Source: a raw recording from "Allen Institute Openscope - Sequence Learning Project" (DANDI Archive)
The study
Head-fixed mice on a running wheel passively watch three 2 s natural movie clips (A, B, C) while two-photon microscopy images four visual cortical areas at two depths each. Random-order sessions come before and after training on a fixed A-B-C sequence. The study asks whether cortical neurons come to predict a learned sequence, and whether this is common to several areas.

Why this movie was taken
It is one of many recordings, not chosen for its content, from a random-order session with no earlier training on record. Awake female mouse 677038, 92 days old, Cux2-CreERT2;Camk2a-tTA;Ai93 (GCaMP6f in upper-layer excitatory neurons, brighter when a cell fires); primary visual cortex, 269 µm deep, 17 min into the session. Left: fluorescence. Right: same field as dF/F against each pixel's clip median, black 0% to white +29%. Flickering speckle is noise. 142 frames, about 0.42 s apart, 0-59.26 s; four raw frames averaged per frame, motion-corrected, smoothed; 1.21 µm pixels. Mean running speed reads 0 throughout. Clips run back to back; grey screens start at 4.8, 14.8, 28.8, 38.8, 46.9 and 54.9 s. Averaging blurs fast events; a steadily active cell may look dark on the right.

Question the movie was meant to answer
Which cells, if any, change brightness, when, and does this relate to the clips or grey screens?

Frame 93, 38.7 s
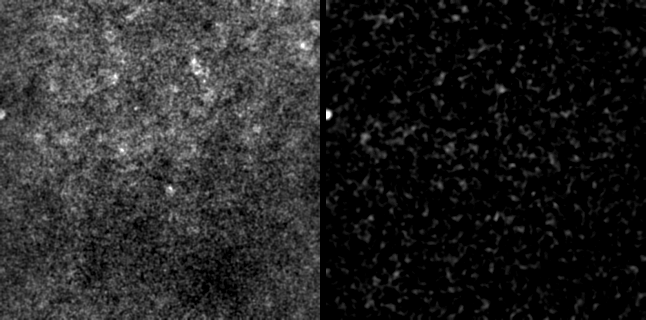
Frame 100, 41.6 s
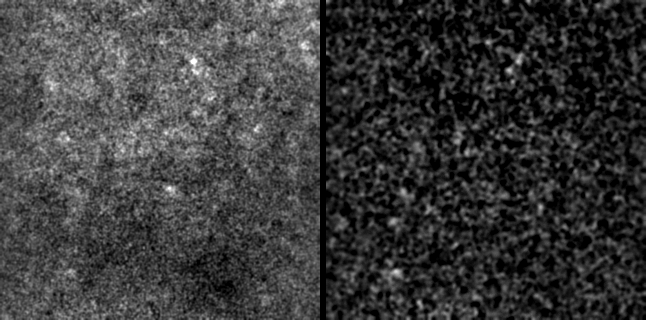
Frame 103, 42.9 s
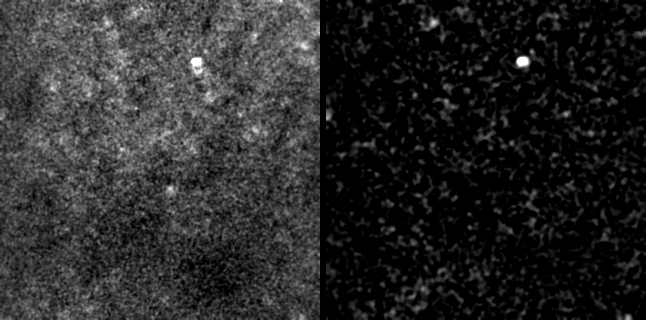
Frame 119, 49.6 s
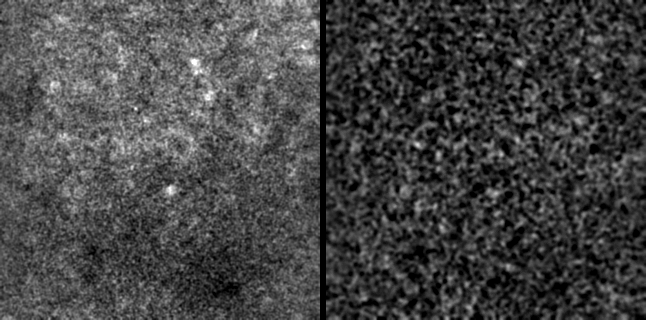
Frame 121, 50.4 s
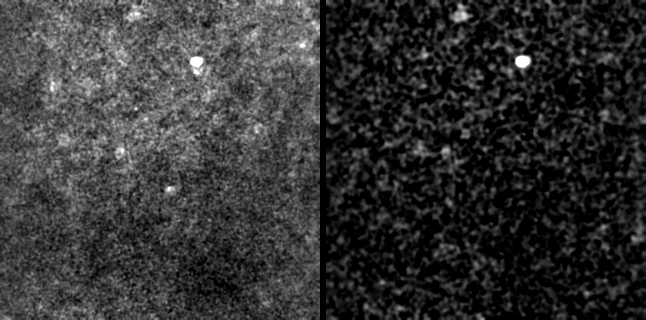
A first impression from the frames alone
The strong neuron bursts 1.1-1.6 s into clip B only when B follows a grey screen. The notes call this cell untied to any clip, but sorting by what came before B gives a cleaner rule. Clip B follows grey exactly twice (onsets 40.8 and 48.9 s), and both times the soma saturates about 1.1-1.6 s in (42.4 and 50.4 s). B clips that follow another clip (onsets 2.8, 24.8, 36.8 and 50.9 s) show no such burst at that moment, including the B that directly repeats B. The B at 18.8 s differs: firing starts at the clip change and is already under way. Inference: the response may depend on recent visual history, for example release from adaptation after 2 s of grey, rather than being random. Bursts from 28.2 s (in C after B) and 18.9 s do not fit the rule, and only two post-grey B clips exist here, so chance remains possible.

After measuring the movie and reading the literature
Two post-grey bursts do not prove a rule
One mouse brain cell fired at nearly the same late moment of a film clip both times the clip followed a blank screen, but it was also active then in one of five other showings, so two trials cannot separate a history effect from an unreliable cell and coincidence.

The test that could settle this claim, sorting every B showing of the session by what came before, cannot be run: the excerpt holds only two B clips after grey.

Neurons in visual cortex often answer natural movies with rare, brief bursts, and recent visual history can change them. The first reader proposed that one V1 cell bursts late in clip B only if grey came just before. The bursts are real: the soma brightens by about 16-22% at +1.65 and +1.53 s in 2 of 2 post-grey Bs. They come from one soma, without image motion or a shared field-wide rise.

"Only" is too strong. In 1 of 5 other B clips (18.8 s, after C) the cell is already firing and still bright at +1.4 s. The rule holds only for new onsets, and the B-after-B control starts during a previous burst. Three of five major bursts, including one the reader missed near 11 s, lie outside the rule.

Coincidence remains plausible. Shifting the burst times recreates the exact rule in 7.5% of draws. Relabelling which two Bs followed grey gives p 0.048-0.143 by window, with a floor of 0.048. Arbitrary pairs of Bs attract as many cells as the post-grey pair in 19% of cases, and over six movies post-grey rules are met 6 times against 4.66 expected. This movie's population responds no more after grey (0.31 against 0.38 z). The rule is absent in 0 of 3 other movies able to test it (that is, none shows it); the same field 14 days later gives one uninformative silent trial.

Some results point the other way. Perfect predecessor-clip rules of any kind are met by 22 of 209 cells over six movies, against 10.1 under time shifts (p 0.005; main movie 7 of 38, p 0.03). Timing across the field is therefore not random; unreliable clip locking could produce this, but that was not separated. Population responses were larger after grey in 4 of 6 movies, none below p 0.05. Three of the cell's five onsets fall in B (P 0.04, uncorrected).

My inference is an irregular cell, perhaps with an unreliable preference for B. Adaptation is untested. The nearest paper opened, PMC8397750, already describes sparse, stochastic movie episodes in mouse V1; only the grey dependence would be new. Four-frame averaging blurs onsets by 0.42 s and could hide small events or earlier starts; clipping hides peak size; neither creates the bursts. The 59 s excerpt, which limits the trials to two, could by itself produce the rule. No source paper was found.

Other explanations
1) Release from adaptation, or another grey-history gain, about 10%. For: 2 of 2 against 0 of 5 new onsets at similar phase; label p 0.048-0.143; population larger after grey in 4 of 6 movies; 3 of 24 ROIs in rec_16014663 fit post-grey A, equalled by 17% of subsets, n 2 against 2. Against: activity in B after C; bursts in C after C and C after B; no population effect in this movie; subset test 6 against 4.66. Mechanism untested.
2) Roughly 8 s burst rhythm matched by the 8.1 s spacing of the two post-grey Bs (a form of clip-unrelated bursting). For: 10.9 to 18.9 s repeats the interval under different stimuli. Against: only four intervals (8.0, 9.2, 14.3, 8.0 s). Not established.
3) Motion, neighbour bleed-through or global brightness, under 2%. Against: drift at most 0.2 px, single-soma footprint, neighbour r 0.14; mean of other ROIs -0.9 to +0.75 z at the bursts.
4) Arousal or eye movement, about 3%: running reads 0; no pupil data here, not testable.

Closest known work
Nearest: PMC8397750 (opened by passages): mouse V1 excitatory neurons answer natural movies in sparse, well-timed but stochastic episodes, with gain unstable over weeks. Same: bursts at a movie moment on some showings only. Differs: every repeat began with 5 s grey, so predecessor was not varied. Left as new: only the unproven idea that a grey predecessor decides which showings get the burst.
PMC12803279 (opened by passages): stimulus-specific adaptation and global context change mouse V1 L2/3 responses; gratings, population level.
PMC10724159 (opened by passages): V1 adaptation to stimulus probability, including movie segments; 5 min environments, not a single blank.
PMC4537103 (opened by passages): a flash gives late V1 responses that affect later ones; flashes and gratings.
PMC3789212 (opened by passages): mouse V1 contrast adaptation; gratings.
PMC10849505 and PMC13496207 (search abstracts only): timing and omission responses.

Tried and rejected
Motion, neighbour contamination and global brightness as the source of the bursts. A claim from the first draft, that predecessor rules in this field are only at chance, was withdrawn: 7 of 38 exceeds both independent (mean 3.0, max 6 of 40) and shared shifts (mean 2.9, p 0.03). A perfect-rule window test at +0.6 to 2.2 s found 0 of 38 cells because B at 18.8 s was also high (3.4 z). Single post-grey B in rec_16014663 gave a larger population mean (1.04 against 0.11 z, n 1 against 3), too few to use. Same-field registration: score 0.63, positive control 0.95, other-depth control 0.18.

